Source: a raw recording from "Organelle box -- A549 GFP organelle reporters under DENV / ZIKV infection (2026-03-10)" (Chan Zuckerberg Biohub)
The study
Live A549 human lung adenocarcinoma cells, each well carrying one GFP-tagged organelle marker, were imaged in 3D on a spinning-disk confocal in two uninfected wells, one dengue-infected well and one Zika-infected well.

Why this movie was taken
It is one of 16 Zika fields (well D1) with this marker, collected alongside 32 uninfected fields (wells A1, B1) and 8 dengue fields (C1), so that organelle and cell appearance can be compared across conditions. It was not chosen for what it shows and may be uneventful. Left: GFP-tagged NPM1, a nucleolus marker, as a maximum projection that may not span the whole cell depth (gamma 0.7; brightest parts can saturate). Right: label-free phase, one plane, reconstructed from brightfield. There are only 4 frames, at 0, 6, 12 and 18 h after the first; filming began a few hours after virus was added, dose not given. Scale 0.353 µm per pixel. No channel reports which cells are infected. Cells can move, divide or detach unseen between frames. Bleaching, drift and focus are uncorrected. Fields of one well may overlap and are not independent replicates.

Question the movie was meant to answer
In a well given Zika virus, do the NPM1 signal, the nuclei or the cells' number and shape change over 18 h, and if so, how?

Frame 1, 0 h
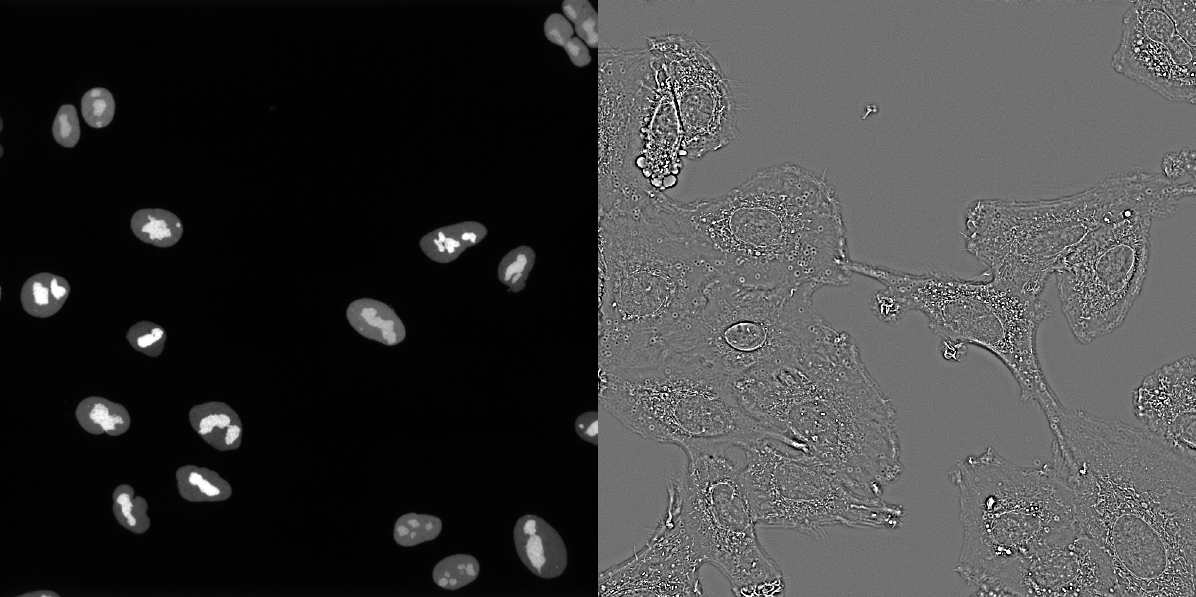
These A549 lung cells carry GFP-NPM1, a protein that shuttles through the nucleus but concentrates in the granular component of the nucleolus, where it helps assemble ribosomal subunits. NPM1's enrichment depends on active rRNA synthesis; in other work, blocking RNA polymerase I makes nucleoli round up and lets NPM1 spread into the nucleoplasm. Zika replicates on ER membranes in the cytoplasm, but flavivirus capsid proteins are known to reach nucleoli, so the experiment asks whether infection disturbs this compartment, the nucleus or cell survival.

At this point, a few hours after virus was added, most cells look like active interphase cells. NPM1 fills one or two large, irregular, lobed nucleoli above a dim, even nucleoplasm, as expected when ribosome production is running. Nucleolar enrichment varies: some nuclei have much weaker contrast, and two neighbours in the lower part of the field hold several small, rounder nucleoli, possibly sisters that divided recently. Differences in reporter expression could also contribute.

About twenty nuclei are in view, a few indented, with no mitotic figure evident. Most cells are flat and spread, in patches with open space between them; one stretches between neighbours, and one near the top carries a cluster of vesicles or blebs. None of this identifies which cells are infected.

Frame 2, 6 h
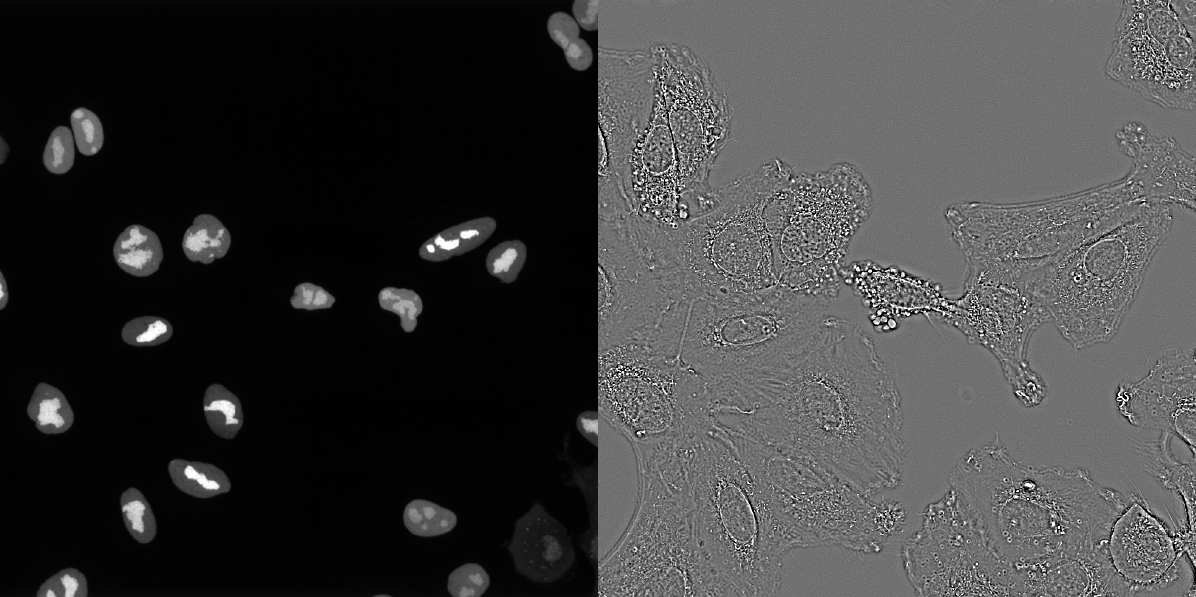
The population is still cycling. The cell that had stretched between neighbours has been replaced by two still-touching cells with small, misshapen nuclei, whose combined NPM1 is close to the single cell's. They are probably daughters, though the division fell between frames, and both have rebuilt large nucleoli, implying resumed ribosome production. One has contracted and is beaded with blebs or vesicles, which could be stress or incomplete respreading.

At lower right, a large spread cell has given way to a compact one with NPM1 dim throughout, tiny NPM1 foci in its cytoplasm and one small, brighter, bean-shaped nucleus. A second cell at the field edge, touching it through a narrow contact, is equally dim. This suits a telophase or early G1 pair re-importing NPM1: in mouse fibroblasts, nucleophosmin persists in such cytoplasmic, nucleolus-derived foci into G1 (PMC3347620).

Left of centre, two cells with rounded, notched nuclei adjoin where one lay. They may be daughters, but together they carry over twice that cell's NPM1 and the neighbour farther left has vacated its place, so it more probably crept in.

Elsewhere nucleoli stay large and lobed, with no field-wide NPM1 dispersal. The lower neighbour with several small nucleoli still has them, which weakens my recent-division explanation.

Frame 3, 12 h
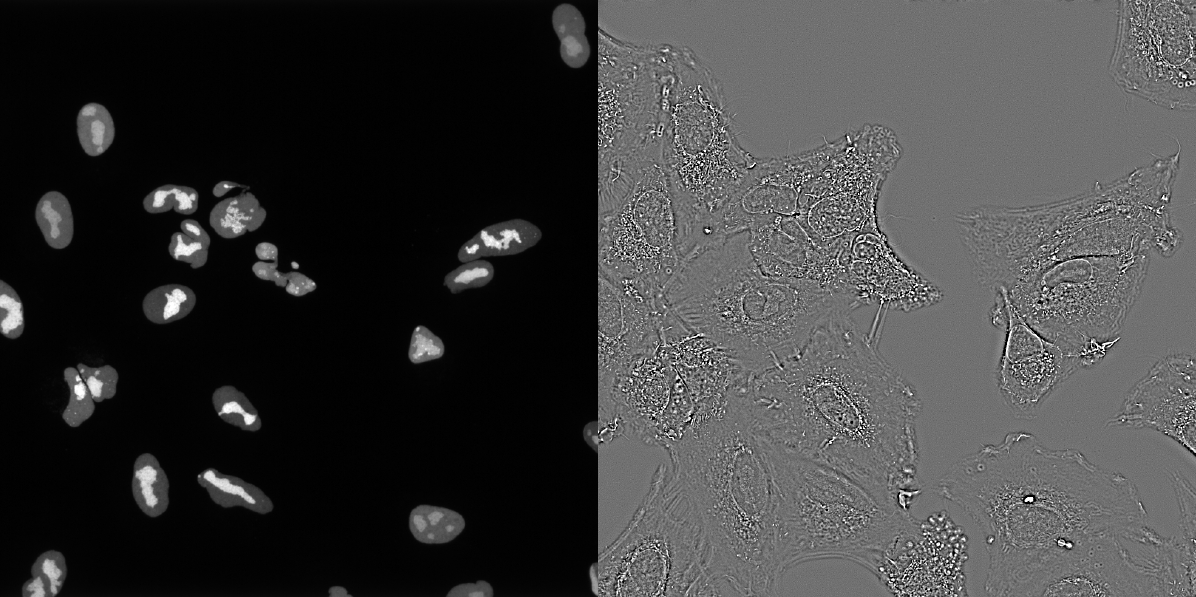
The clearest change is nuclear damage in one cell, while neighbours keep dividing. The contracted, beaded cell noted at 6 h has probably joined the left group and respread, but its nucleus is now lobes joined by thin bridges plus a separate fragment, with NPM1 in small spots over a bright nucleoplasm. That suits a faulty division or early apoptosis; Zika can't be assigned as the cause. Its presumed sister has moved away and shrunk to a teardrop shape.

Lower left, one nucleus has been replaced by two abutting nuclei with compact nucleoli, probably daughters. Left of centre, the rounded pair has become three cells: the left one has probably divided into two with smaller, folded nuclei, while the right one keeps a large lobed nucleus with a broken-up nucleolus and a tapered fragment beside it.

No cell now shows dispersed NPM1. The compact lower-right cell has left its place, and a nucleus with NPM1 fully confined lies at the field edge close by. The pair has probably finished nuclear re-import and moved partly out of view, though I can't confirm identity.

At the bottom edge, a cell has filled with vesicles or blebs, whereas the upper-left cell that carried them at 0 h looks spread and smooth. Most nucleoli remain large and lobed.

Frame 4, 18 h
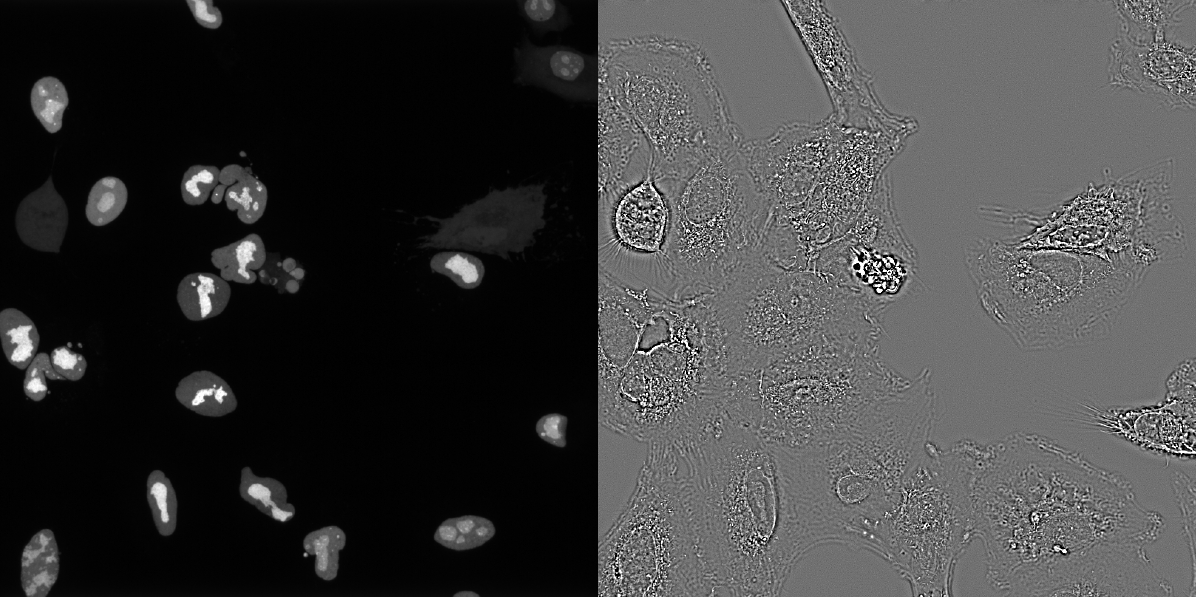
The damaged cell beside the left-of-centre group has now died. Its lobed nucleus has become separate NPM1-dim spheres inside a shrunken, dense cell body, which suits apoptosis, perhaps after a faulty division. Neighbouring nuclei survive but are deeply folded, with small satellite fragments there and in the lower-left pair, probably reflecting chromosome missegregation or nuclear-envelope weakness.

Near the left edge, a rounded cell anchored by retraction fibres has lost its nucleolus and spread NPM1 throughout its volume, with a faint central exclusion that could be chromosomes. This is probably mitosis, and the cell is probably the one that was blebbing at 0 h. The upper cell of the right-hand pair has dispersed NPM1 to a similar level and also lost its nucleolus, but it is ragged and only partly retracted. It could be rounding for mitosis or losing its nuclear envelope; one frame cannot decide.

At top right, a cell with a dumbbell-shaped nucleus has been replaced by two cells joined by a short bridge, each with some cytoplasmic NPM1 and small, round nucleoli. They are probably daughters still re-importing NPM1 and rebuilding nucleoli.

The vesicle-filled bottom-edge cell seems to have respread, so blebbing need not mean death. The teardrop cell's fate is unclear. Most nucleoli persist; without an infection marker, Zika cannot be assigned as the cause.

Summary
NPM1 concentrates in the nucleolar granular component, where it helps assemble ribosomes, so its position reports on nucleolar organisation and on whether the nuclear envelope is holding. At 0 h, most A549 cells were spread interphase cells with large, lobed nucleoli, suggesting active ribosome production. By 6 h, the stretched cell had been replaced by two touching cells, probably daughters, with small, misshapen nuclei, and a dim lower-right pair with cytoplasmic NPM1 foci was probably leaving mitosis. At 12 h, one nucleus, probably belonging to one of the stretched cell's daughters, had become bridged lobes with a fragment, and probable divisions had occurred at lower left and left of centre. By 18 h, the bridged nucleus had broken into NPM1-dim spheres in a dense, shrunken cell, which suits apoptosis. A rounded cell near the left edge was probably in mitosis, a top-right pair had probably just divided, and a ragged right-hand cell had dispersed NPM1, from mitotic entry or envelope failure. Most other cells kept large nucleoli throughout.

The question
The movie answers partly. NPM1 shows no field-wide dispersal or progressive nucleolar loss: in six nuclei compared at 0 and 18 h, the nucleolar-to-nucleoplasmic ratio changed by less than a fifth. In neural progenitors and neurons, Zika lowered nucleolar NPM1 in cells examined days after infection (PMC5709411), so 18 h may be too early, or few cells here may be infected. NPM1 does disperse in single cells, mostly as expected for mitosis and its exit. Folded, lobed or fragmented nuclei become more common at 12 and 18 h. Nuclei rise from about 20 to 24 by 6 h and then level off, with division, death and movement across the edges all contributing. Cells contract, bleb and respread, with one probable death at 18 h. Whether Zika causes any of this is not answered: infection is unmarked, and the three uninfected fields I compared also contain cells with dispersed NPM1, and two have strongly lobed or fragmented nuclei.

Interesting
1. Misshapen nuclei and satellite fragments gather in the left-hand groups and near the lower edge at 12–18 h. This could mean missegregation followed by micronuclei, or envelope rupture. Zika raises mitotic errors in neural progenitors (PMC5180086), but uninfected A549 fields show similar nuclei, so the cause is uncertain. Image histone and lamin every few minutes, with an infection reporter, in infected and uninfected wells.

2. NPM1 fills entire cells dimly, but cell shape differs: rounded with retraction fibres near the left edge, still ragged and partly spread on the right (18 h). The first is probably mitotic. The second may be rounding for mitosis or have lost its nuclear barrier; confidence in either is low. Test with phospho-histone H3, a nuclear-import reporter and a membrane-permeability dye.

3. One lower-right nucleus, apparently the same cell, keeps several small, round, weakly enriched nucleoli for 18 h, with NPM1 only about twice the nucleoplasmic level in every frame. Persistence argues against recent division and suggests a stable state, perhaps low rRNA synthesis. Its nucleoplasm is no dimmer than its neighbours', so low reporter expression alone is a poor explanation. Confidence is moderate for persistence and low for cause. Measure nascent rRNA with 5-ethynyl uridine, alongside endogenous NPM1 and viral antigen.

